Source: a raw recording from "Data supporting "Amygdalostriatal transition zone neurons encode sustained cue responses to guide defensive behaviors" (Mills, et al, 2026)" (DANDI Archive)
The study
The authors imaged calcium in Drd1a- or Drd2-expressing neurons of the amygdalostriatal transition zone (ASt) in freely moving mice, during a task with a reward tone and a shock tone, an unpaired control version, or contextual fear conditioning. It asks how these neurons represent threat and reward cues and how this relates to defensive behaviour.

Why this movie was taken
It is one of many trials, not chosen for its content (imaged trial 21 of 30). Male Drd1a-Cre mouse K029, unpaired control: tones do not predict reward or shock. One-photon head-mounted Miniscope; indicator not named, brighter when a neuron is active. Left: fluorescence, mostly out-of-focus glow. Right: local change from each pixel's baseline, smoothed, diffuse background subtracted; active cells are bright spots, paired light and dark edges are residual motion. 140 frames over 28.07 s, about 0.2 s apart, each averaging 3 raw frames; motion-corrected by the authors, cropped and enlarged. Scale not recorded. The tone, control counterpart of the shock tone, starts at 8.8 s (nominally 10 s). Shock or reward deliveries are not logged; no port entry detected. Tracked body speed (1.4 s bins) is highest at about 1.4-2.8 s, with further high bins around 10-14 s and 22 s.

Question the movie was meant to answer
Does the activity of Drd1a-expressing ASt neurons change around a tone that predicts no outcome, in which cells and when, and does it relate to the mouse's movement?

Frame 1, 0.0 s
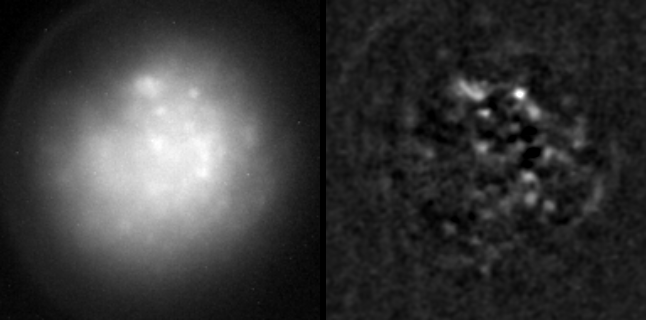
The cells filmed here are Drd1a-expressing neurons of the amygdalostriatal transition zone, a striatum-like strip beside the amygdala. From other work, most such cells are GABAergic spiny projection neurons: they rest hyperpolarised and fire when enough cortical, thalamic or amygdalar glutamate input converges, while dopamine acting on D1 receptors raises their excitability through cAMP. Spikes open voltage-gated calcium channels, so the indicator brightens within a fraction of a second and fades more slowly as calcium is buffered and pumped out. The signal therefore reports recent firing, not single spikes.

The tone is still 8.8 s away, and because in this mouse it predicts neither shock nor reward, any response should reflect sound, salience or movement more than a learned outcome. Sound can reach these cells: in slices, every recorded neuron of this zone received auditory thalamic input [PMC13684785].

The population is already sparsely active. One compact, probably somatic spot stands well above its own baseline, with a dimmer one close by and another deeper in the field, while most of the tissue is quiet. The brain sits slightly off its usual position, so many of the faint spots and dark patches between them are probably displacement edges rather than firing or silenced cells. The oblique streak near the strongest cell is probably such an edge too. What remains is spontaneous or behaviour-linked activity, with no tone to explain it.

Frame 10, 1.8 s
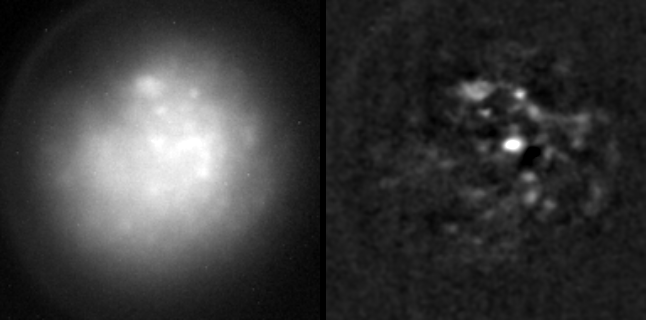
One Drd1a neuron in the middle of the field has fired a strong burst, while its neighbours have not joined in. Barely above baseline at the start, its soma begins to brighten by 0.4 s, climbs steeply to about 1.2 s and is still high at 1.8 s. A rise over most of a second suggests a train of spikes adding calcium faster than the cell clears it. The same spot brightens in the raw fluorescence without a comparable shift of nearby cells, which argues against motion. The cell that was strongest at first holds, then dims slightly.

With the tone 7 s away, sound cannot be the cause. The rise starts before the fast-movement bin at 1.4 s, so this cell may take part in preparing or starting movement, but one event and coarse speed bins cannot separate that from coincidence. The faint line and broadening patch appearing toward the field's edges as speed rises are more likely tissue shift or diffuse neuropil signal than newly active somata.

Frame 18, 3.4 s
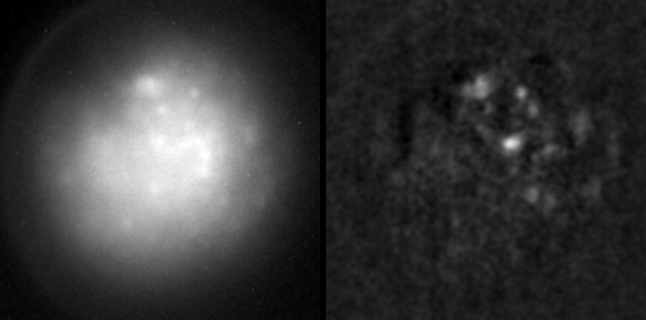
The central Drd1a neuron has passed its peak but keeps most of its calcium. Allowing for tissue position, its soma loses only about 15% between 1.2 and 3.2 s and remains the brightest cell at 3.4 s, so some continued spiking, slow clearance or the indicator's own off-rate could all be holding it up. Its apparently steeper dimming comes largely from the brain settling back at about 1.9 s from an offset that had inflated the earlier peak. No new cell ignites clearly, and the other active spots hold or weaken.

The dark patch beside this neuron shrinks steadily and is nearly gone by 3.2 s. It outlasts the brain's return to position, so a neighbouring cell recovering from unusually low calcium is more likely than a motion edge, though a focus change or background subtraction could contribute. The streak toward the field's edge fades by 2.4 s, more like motion or neuropil than a soma.

The cell's calcium stays high after the fast-movement bin ends at 2.8 s, so it does not simply follow running speed; a role at movement onset remains possible.

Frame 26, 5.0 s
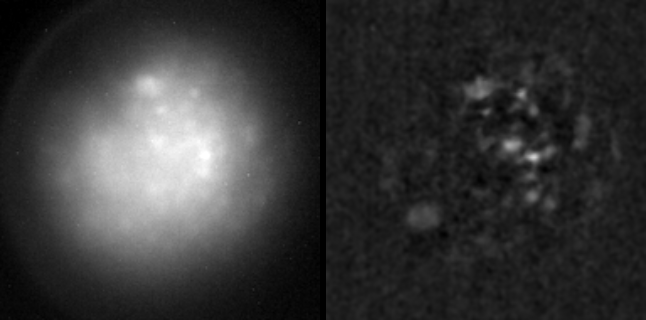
Activity among these Drd1a neurons is passing to different cells, with the tone still almost 4 s away. As the central neuron keeps clearing its calcium, a close neighbour brightens from about 4.0 s and by 5.0 s matches or exceeds it. Its raw fluorescence also rises in place, and the climb continues after the brief tissue shift at 3.6 s, so firing is likely, though thin light and dark edges around it suggest some residual motion. The slow ramp fits repeated spiking. One cell rising as the other falls could hint at lateral inhibition, but separate excitatory inputs explain it equally well.

Far from this group, a broad, soft-edged round signal is absent at 4.4 s, present by 4.8 s and still there at 5.0 s. It is probably a neuron above or below the focal plane starting a burst, blurred by scattered light.

Neither onset falls in a listed high-speed bin, so fast running is not required for these cells to become active.

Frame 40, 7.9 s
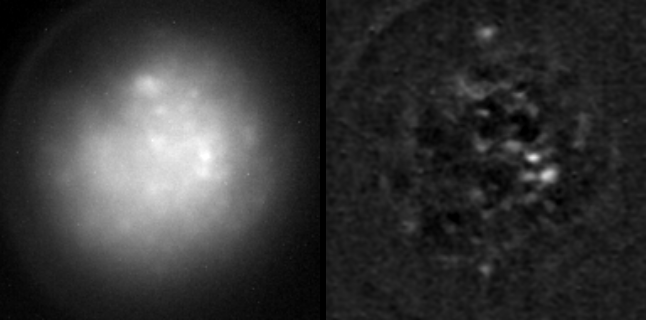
Activity in this Drd1a population moves on again before the tone. The close neighbour that took over from the central neuron keeps firing to about 6.1-6.5 s, then dims modestly while the central cell continues to lose calcium. From 6.5 s a third cell just beyond them ramps up, becoming one of the two strongest by 7.5 s and holding at 7.9 s, and a weaker spot beside it rises with it. Their adjacency could reflect shared excitatory input, though scattered light or tissue shift could link them too.

At the far edge another probable neuron climbs steadily from about 5.2 s to 7.9 s, and a spot at the opposite margin brightens from about 7 s. Dark patches spread among the cells from 6.5 s and an arc appears at the field's edge, so the tissue has shifted somewhat, but the far-edge cell was rising before that and both spots stay compact once the shift is allowed for. Their separate onsets suggest independent inputs rather than a travelling event.

The broad round signal halves by about 5.5 s and then lingers faintly. Its brief course while the tissue is steady fits a short burst in an out-of-focus cell or in neuropil better than motion.

With the tone still to come and no listed high-speed bin here, neither explains this turnover.

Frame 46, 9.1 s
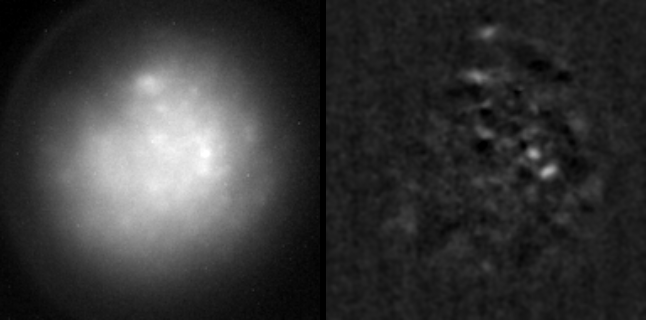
The tone begins at 8.8 s without recruiting any clear new Drd1a neuron in its first 0.3 s. The two strongest cells are already past their peaks when it sounds: the third cell loses about 30% of its signal between 7.7 and 8.7 s and the close neighbour about a fifth. Both remain bright at 9.1 s, so their firing or residual calcium carries across tone onset, and their decline cannot be blamed on the sound. The far-edge cell is near its highest as the tone starts, having built up beforehand. An unpredictive sound may drive these cells weakly, but a slow calcium rise could still be building.

What changes abruptly is the tissue's position. Between 8.7 and 8.9 s the dark patches and many faint spots largely vanish, then by 9.1 s new paired light and dark edges appear and both strong cells are slightly displaced together. The elongated signal that sharpens far from them at 9.1 s is therefore not secure as a tone response. The mouse may have moved its head at the sound, ahead of the 10 s speed rise, though chance timing is possible.

The weak companion of the third cell fades too quickly for calcium clearance, so my shared-input suggestion now looks unlikely; it was probably motion.

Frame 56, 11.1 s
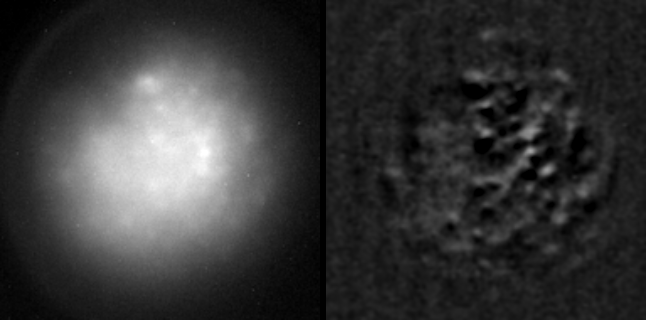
A Drd1a neuron at the margin of the active group begins to raise its calcium about 1 s into the tone. It is at baseline to 9.4 s, then a faint, compact soma climbs from about 9.8 s through 10.6 s while the tissue is still steady, so motion did not create it. The onset also falls at the start of the 9.8-11.2 s fast-speed bin, so a delayed sound response and movement-related drive cannot be separated. No other visible cell joins it clearly, though weak or deeper cells could be missed.

The two cells active before the tone keep losing calcium, continuing declines that started before it, so their waning is not evidence of suppression by the sound. A small spot at the far edge persists through the steady frames and fades slowly, so it is probably an active cell, while the elongated signal nearer the group is lost by 9.7 s, as motion would be.

At 11.1 s paired light and dark edges and an oblique streak appear together across the field. Within the 10-14 s high-speed period this is best read as brain movement, not a population burst; it obscures weaker cell responses to running.

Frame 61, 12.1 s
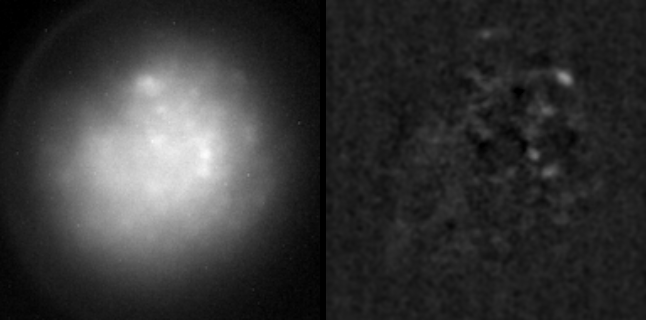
The Drd1a neuron at the margin of the active group keeps raising its calcium, about 2-3 s into the tone and during the 10-14 s high-speed period. Its compact soma, faint at 11.1 s, becomes gradually clearer and is the brightest local signal by 12.1 s. Its climb continues smoothly through the displacement and after it collapses, which favours sustained spiking over motion. Having begun about 1 s after the tone and as speed rose, this one rise cannot be assigned to either.

The tissue holds its displaced position until about 11.7 s, then largely returns by 12.1 s. The oblique streak and most paired edges vanish with it, confirming brain movement rather than a population burst. Two compact spots within the group and the small far-edge spot outlast it, so they are probably active cells or cells still clearing calcium. Most of the population remains quiet, so neither the tone nor faster movement has broadly recruited it.

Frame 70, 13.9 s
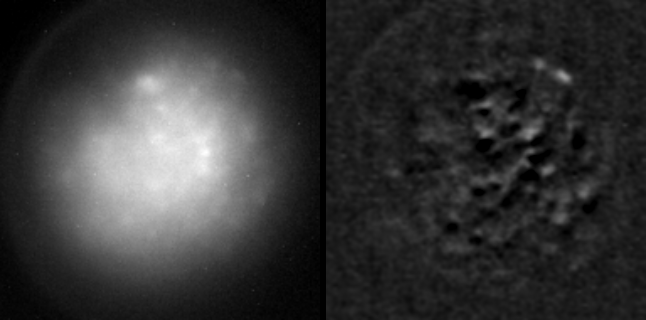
The Drd1a neuron at the margin of the active group keeps its calcium high about 4-5 s into the tone. Its soma is brightest around 12.5-12.9 s and only modestly dimmer by 13.9 s. Because it stays compact and in place while the surrounding motion pattern fades and returns, this firing reading is now firmer. The slow decline fits spiking that is tapering off rather than stopping abruptly.

The tissue is steadiest at 12.9 s, giving a clean look within the high-speed period: besides this neuron, only two weak spots in the group and the faint far-edge spot stand out. Neither the continuing tone nor faster movement therefore drives a broad response among visible cells. The far-edge cell then loses its remaining signal.

From 13.3 s the paired edges and oblique streak rebuild together, strongly by 13.9 s, as the brain shifts again. A small spot that emerges beside the marginal neuron during this shift may be another cell, but motion could equally produce it.

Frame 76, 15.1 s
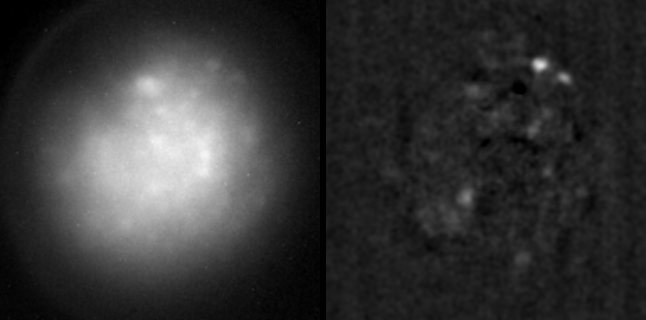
A second Drd1a neuron at the margin of the active group is now firing, about 5-6 s into the tone. This is the small spot I had left open as possible motion: its soma brightens gradually from 13.9 s, passes its dimming neighbour by about 14.5 s, and is the strongest local signal at 15.1 s, when most paired edges have vanished. It also becomes visible in the raw fluorescence, so motion no longer explains it. The earlier marginal cell keeps a weaker calcium signal, so activity is again passing between neighbours rather than rising in both together.

Another probable neuron, far across the field, emerges from about 14.5 s and outlasts the motion; the soft glow beside it may be neuropil or out-of-focus cells. A faint spot farther out, clear only at 15.1 s, is not yet secure.

Brain displacement peaks near 14.5-14.7 s, just after the listed high-speed period. These staggered rises fit neither a sharp tone response nor simple speed tracking.

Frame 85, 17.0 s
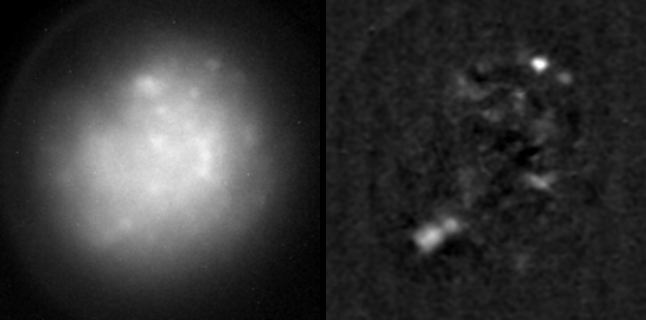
Firing is spreading to a distant cluster of Drd1a neurons, 6-8 s after tone onset, while the marginal pair continues its handover. The second marginal cell builds to a plateau by about 16.2-16.6 s and stays high, so it is probably still spiking, as its older neighbour slowly clears calcium.

In the far cluster, the neuron seen at 15.1 s dims, and a compact spot strengthens steadily from about 15.3 s within the soft glow I had read as neuropil or out-of-focus cells; at least part of that glow is now probably a soma. A larger signal beside it starts near 16.5 s and is bright by 17.0 s, also lifting the raw fluorescence, as a fast burst would. Within the same half second an elongated signal in the main group brightens, and the soma that was strongest at 0.0 s begins to recover from a low level. Overall tissue displacement is small here, so these near-coincident rises are probably neural, perhaps a shared input; dark patches beside the elongated signal leave a local focus change possible.

A broad, soft patch is clear at 15.8 s and decays by 17.0 s, perhaps a deeper cell. The faint far-out spot lasts to 16.6 s, so it is more credible as a neuron. These onsets, outside listed high-speed bins, fit neither a locked tone response nor running.

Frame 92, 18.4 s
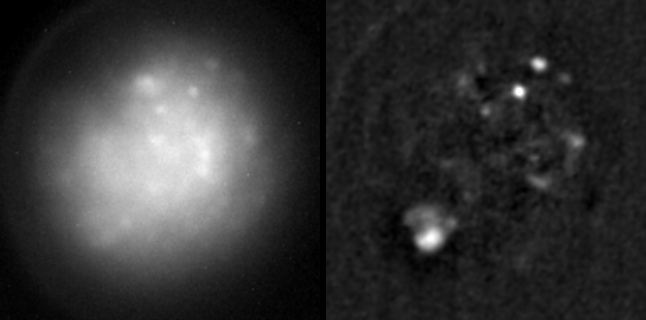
Two separate groups of Drd1a neurons are now firing together, 8-9.6 s after tone onset. In the far cluster, the large cell reaches its peak at about 17.4-17.6 s and has lost roughly a quarter of it by 18.4 s, so its strongest spiking is already over, while its compact neighbour dims. A soft glow appears against it from about 17.8 s and strengthens by 18.4 s. It lies almost exactly where the broad round signal flashed at 4.8 s, so the same out-of-focus cell or patch of neuropil has probably fired again.

Near the marginal pair, the soma that began recovering before 17.0 s ramps steadily and is the strongest signal by 18.4 s. It is the site that was brightest at the start of the recording, so one cell has probably burst twice within 20 s. It also brightens in the raw fluorescence and persists as motion subsides, favouring repeated spiking. The second marginal cell dims modestly. A weaker spot at the field's side, clear from 17.4-17.8 s, survives the settling and is probably a neuron.

The elongated signal fades slowly and outlasts the shift, as cellular calcium would. These rises fall outside listed high-speed bins, and their delays are too long and varied for a single response to tone onset.

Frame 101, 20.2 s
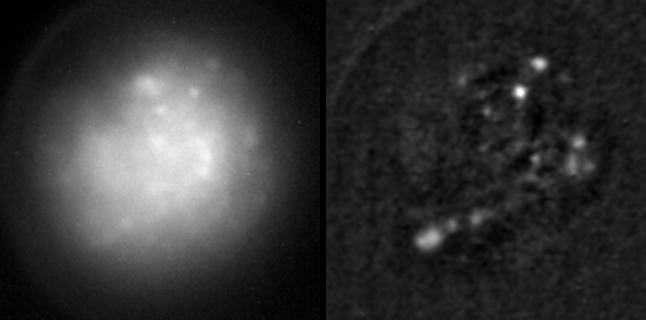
Firing in the far cluster of Drd1a neurons is winding down, 10-11 s after tone onset, as the tone reaches its nominal end at 18.8 s. The large far-cluster cell dims steadily but is still bright at 20.2 s, as expected if calcium is cleared while some spiking continues. The soft glow against it fades faster, mostly gone by 19.8 s, leaving its source, an out-of-focus cell or neuropil, unresolved. Of the two compact somata near the marginal pair, the brighter one peaks at about 18.6 s and has lost roughly 15-20% by 20.2 s, and the other about 10%, so both are probably past their strongest spiking.

Two new candidates emerge: a spot beyond the far cluster, absent at 19.2 s and clear by 19.8 s, and a patch beside the side-of-field cell, faint from about 18.2 s and growing faster from 19.4 s. Both survive as the tissue moves only slightly, which favours cells. The faster rises come about 0.6 s after the nominal tone end, but a link to sound offset is only a possibility in one trial. The elongated signal fades gradually by about 20 s, as a cell clearing calcium would. This turnover precedes the 22 s speed rise.

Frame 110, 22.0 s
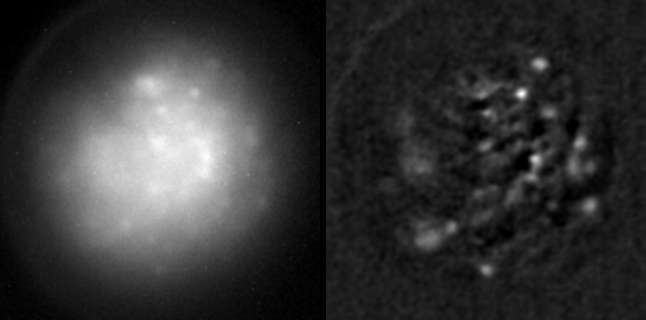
Several Drd1a neurons start firing within about a second of each other as the mouse approaches the last speed rise, over 12 s after tone onset. Below the side-of-field group, a compact spot is faint at 21.0 s, clear at 21.4 s and brighter by 22.0 s. Another, beyond the far cluster, appears at about 21.2 s and climbs quickly, at the site that brightened before the tone at 7-8 s. A third, close to the two compact somata, emerges from about 21.6 s and is bright by 22.0 s. The close neighbour from the early handover also regains a modest signal from about 21.1 s, and part of this survives the tissue shift, so it is probably firing weakly again.

The first two appear before the tissue moves and the third stays compact once the shift is allowed for, so motion is unlikely to have created them. The large far-cluster cell keeps clearing calcium, and the candidate near it fades by 21.4 s. The patch beside the side-of-field cell survives the steady frames, so it is probably cellular. The two compact somata remain active but dimmer.

Paired edges return at 21.8-22.0 s, so many other central spots are mainly brain movement; a soft distant patch is unresolved. These onsets come before the fast bin that starts at about 22.4 s and could accompany movement preparation, but the coarse bins hide when the mouse actually began to move.

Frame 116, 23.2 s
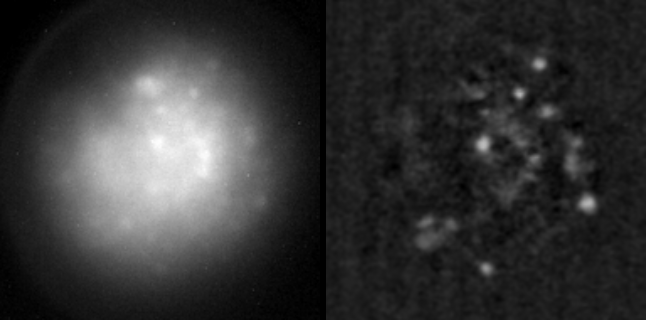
A Drd1a neuron in the middle of the field builds a burst as the last fast bin begins at about 22.4 s, more than 13 s after tone onset. Its soma is only a weak spot at 22.0 s, then brightens through 22.8 s and is still rising at 23.2 s, with a matching rise in the raw fluorescence. Because it strengthens as the surrounding paired edges collapse, firing is far likelier than motion. It lies two to three soma widths from the early central neuron, so this is a different cell: the two movement bouts are accompanied by different neurons here, not by one cell reused.

The cell below the side-of-field group more than doubles its signal, confirming its onset, while the one beyond the far cluster holds. The newly active cell near the compact somata peaks at about 22.3 s and then dims, a brief burst that clears as the tissue settles. The large far-cluster cell and both compact somata keep losing calcium. The close neighbour's modest signal fades gradually rather than snapping away with the edges, so it was partly cellular; the soft distant patch is lost by 22.8 s and is less secure. Recruitment around this movement therefore remains sparse.

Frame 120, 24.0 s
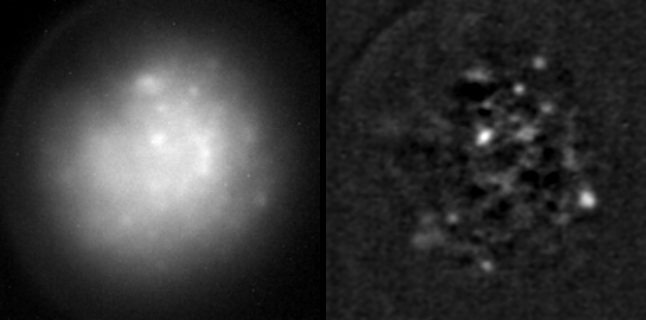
The central Drd1a neuron and the cell below the side-of-field group are still gaining calcium as the listed speed rise ends, more than 14 s after tone onset. Both climb by roughly a third between 23.2 and 24.0 s, including through the steadier frames at 23.4-23.6 s, so each is probably spiking faster than it can clear calcium. The central cell's last gain is less certain in size, because returning displacement adds a bright edge to it, but its rise began before the tissue moved. Calcium that keeps rising late in the fast bin argues against a burst confined to movement onset.

Elsewhere, activity is waning. The compact somata near the marginal pair dim clearly, the cell that burst beside them loses about half its signal, the far cluster fades further, and the spot beyond it is slightly dimmer, while the side-of-field patch changes little. Dark patches and a peripheral arc build from 23.6 s, so brain movement accounts for part of these losses and for most of the new central texture. No new neuron is clearly recruited.

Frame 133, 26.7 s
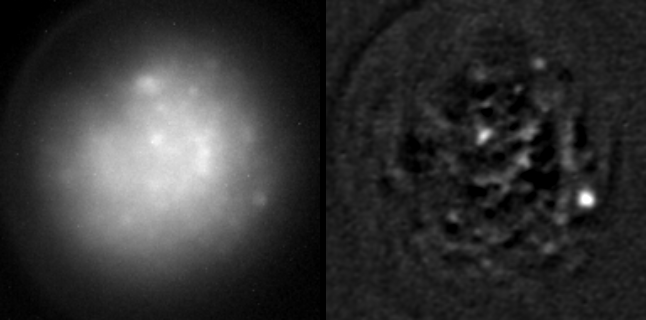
One Drd1a neuron now dominates the field, almost 18 s after tone onset. The cell below the side-of-field group strengthens further to about 25.8 s and stays high to 26.7 s, with a clearer soma in the raw fluorescence. Its signal stays compact while the surrounding motion pattern changes, so repeated spiking is probably adding calcium as fast as it is cleared. Having started near the 22 s speed rise, it outlasts it by several seconds, so it does not simply follow running speed.

The central neuron weakens gradually, mostly after 25.8 s, consistent with waning spikes and calcium clearance, though its displaced edge makes the size of the loss uncertain. The far cluster and the spot beyond it fade almost completely, and one compact soma near the marginal pair dims while the other largely persists.

The branching central texture holds with its dark patches, suggesting sustained tissue displacement rather than recruitment. A faint spot emerging beyond the dominant cell from 25.8 s remains provisional.

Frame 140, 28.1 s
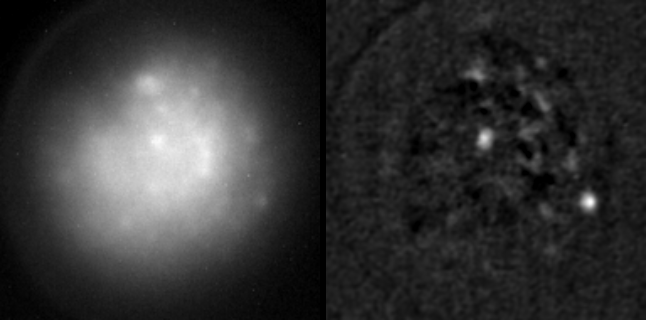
The two Drd1a neurons recruited just before and during the last speed rise are still the most active cells when the recording ends, over 19 s after tone onset. The dominant cell loses about a fifth of its signal over this last stretch, so its spiking is probably tapering although much calcium remains. The central neuron also stays bright: its signal changes from an oblique streak to a rounder soma as tissue displacement eases, so part of the weakening I described earlier may have been motion.

The branching texture fades at 27.1 s, returns by 27.5 s and largely collapses by 28.1 s, confirming brain movement. The faint spot beyond the dominant cell weakens and returns with it, so it is not a secure neuron. The elongated signal sharpening at 28.1 s beside a dark edge is also doubtful.

Across this trial, sparse, mostly staggered bursts pass among cells before and after the tone. No visible cell responds at tone onset itself; the nearest new onset comes about 1 s later, as speed also rose. The links to movement remain suggestive.

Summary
Drd1a neurons here are probably mostly GABAergic spiny projection cells, generally quiet until convergent excitation drives spikes. Spiking admits calcium faster than it is cleared, so bright somata report recent firing. Throughout the trial, small, changing sets of cells are active while most stay quiet.

A central neuron bursts from 0.4 s and declines slowly, mostly after 3 s. Activity then passes to a close neighbour (from 4.0 s) and a third cell (from 6.5 s), while a far-edge cell builds from 5.2 s. These span the 8.8 s tone onset, the neighbour and third cell already declining. Two marginal cells follow, from about 9.8 s and 13-14 s, then a far cluster peaks near 17.5 s as the soma that was brightest at 0.0 s bursts again from about 16.5 s. Between 21 and 22 s several cells start, including one below the side-of-field group and a second, different central neuron; these two remain bright at 28.1 s. Repeated brain displacement hides or mimics weak activity, especially at 0-1.9, 11.1, 14.5, 22 and 24-26.5 s.

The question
Partly. No visible cell starts firing at tone onset, although tissue shift at 8.9-9.1 s could hide a weak response. One marginal cell starts about 1 s later, at 9.8-10 s in steady tissue, but this is also when speed rises, so sound and movement cannot be separated. Auditory input is plausible: in slices, all recorded neurons of this zone received auditory thalamic synapses [PMC13684785]. Cells emerging at 13-18 s have scattered delays. A central neuron rises before the first fast bin, the marginal cell at the second, and several cells at 21-22 s shortly before the last (about 22.4-23.8 s). This suggests a movement link, but the cells differ between bouts and many bursts fall outside fast bins. Such changing membership resembles striatum, where distinct subsets join successive actions with low single-cell reliability [PMC11057506]. One trial from another unpaired mouse also showed no obvious recruitment at tone onset and a clear burst while immobile. One trial cannot establish tone or movement tuning.

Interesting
1. Neighbouring cells fire in turn (4-8 s; 12-15 s). This could reflect lateral inhibition or separate inputs; the handover is moderately secure, its mechanism a guess. In striatum, inhibition between spiny cells is considered weak, with sparse connections and frequent failures [PMC8445048], which favours separate inputs. Test whether pair timing exceeds shuffled data across trials, then silence one cell optogenetically while recording its neighbours.

2. Some sites fire twice: the soma brightest at 0.0 s bursts again at 16.5-23 s, a spot beyond the far cluster is active at 7-8 s and 21-25 s, and a broad out-of-focus signal at 4.8 s reappears at 18 s. Certain cells may be preferentially excitable or share recurring input. Identity is fairly secure for the first two, whose positions match closely, and less so for the broad signal. Extract motion-corrected traces for each cell across all 30 trials and align them with video.

3. The cell below the side-of-field group rises from about 21 s to a peak near 25.8 s and is still bright at 28.1 s, well beyond the speed rise. Nearly 5 s of rising calcium makes prolonged spiking likely, from persistent excitation or a depolarised state; its final fade could be slow clearance alone. Compare isolated decay times, and record voltage or spikes in these cells.

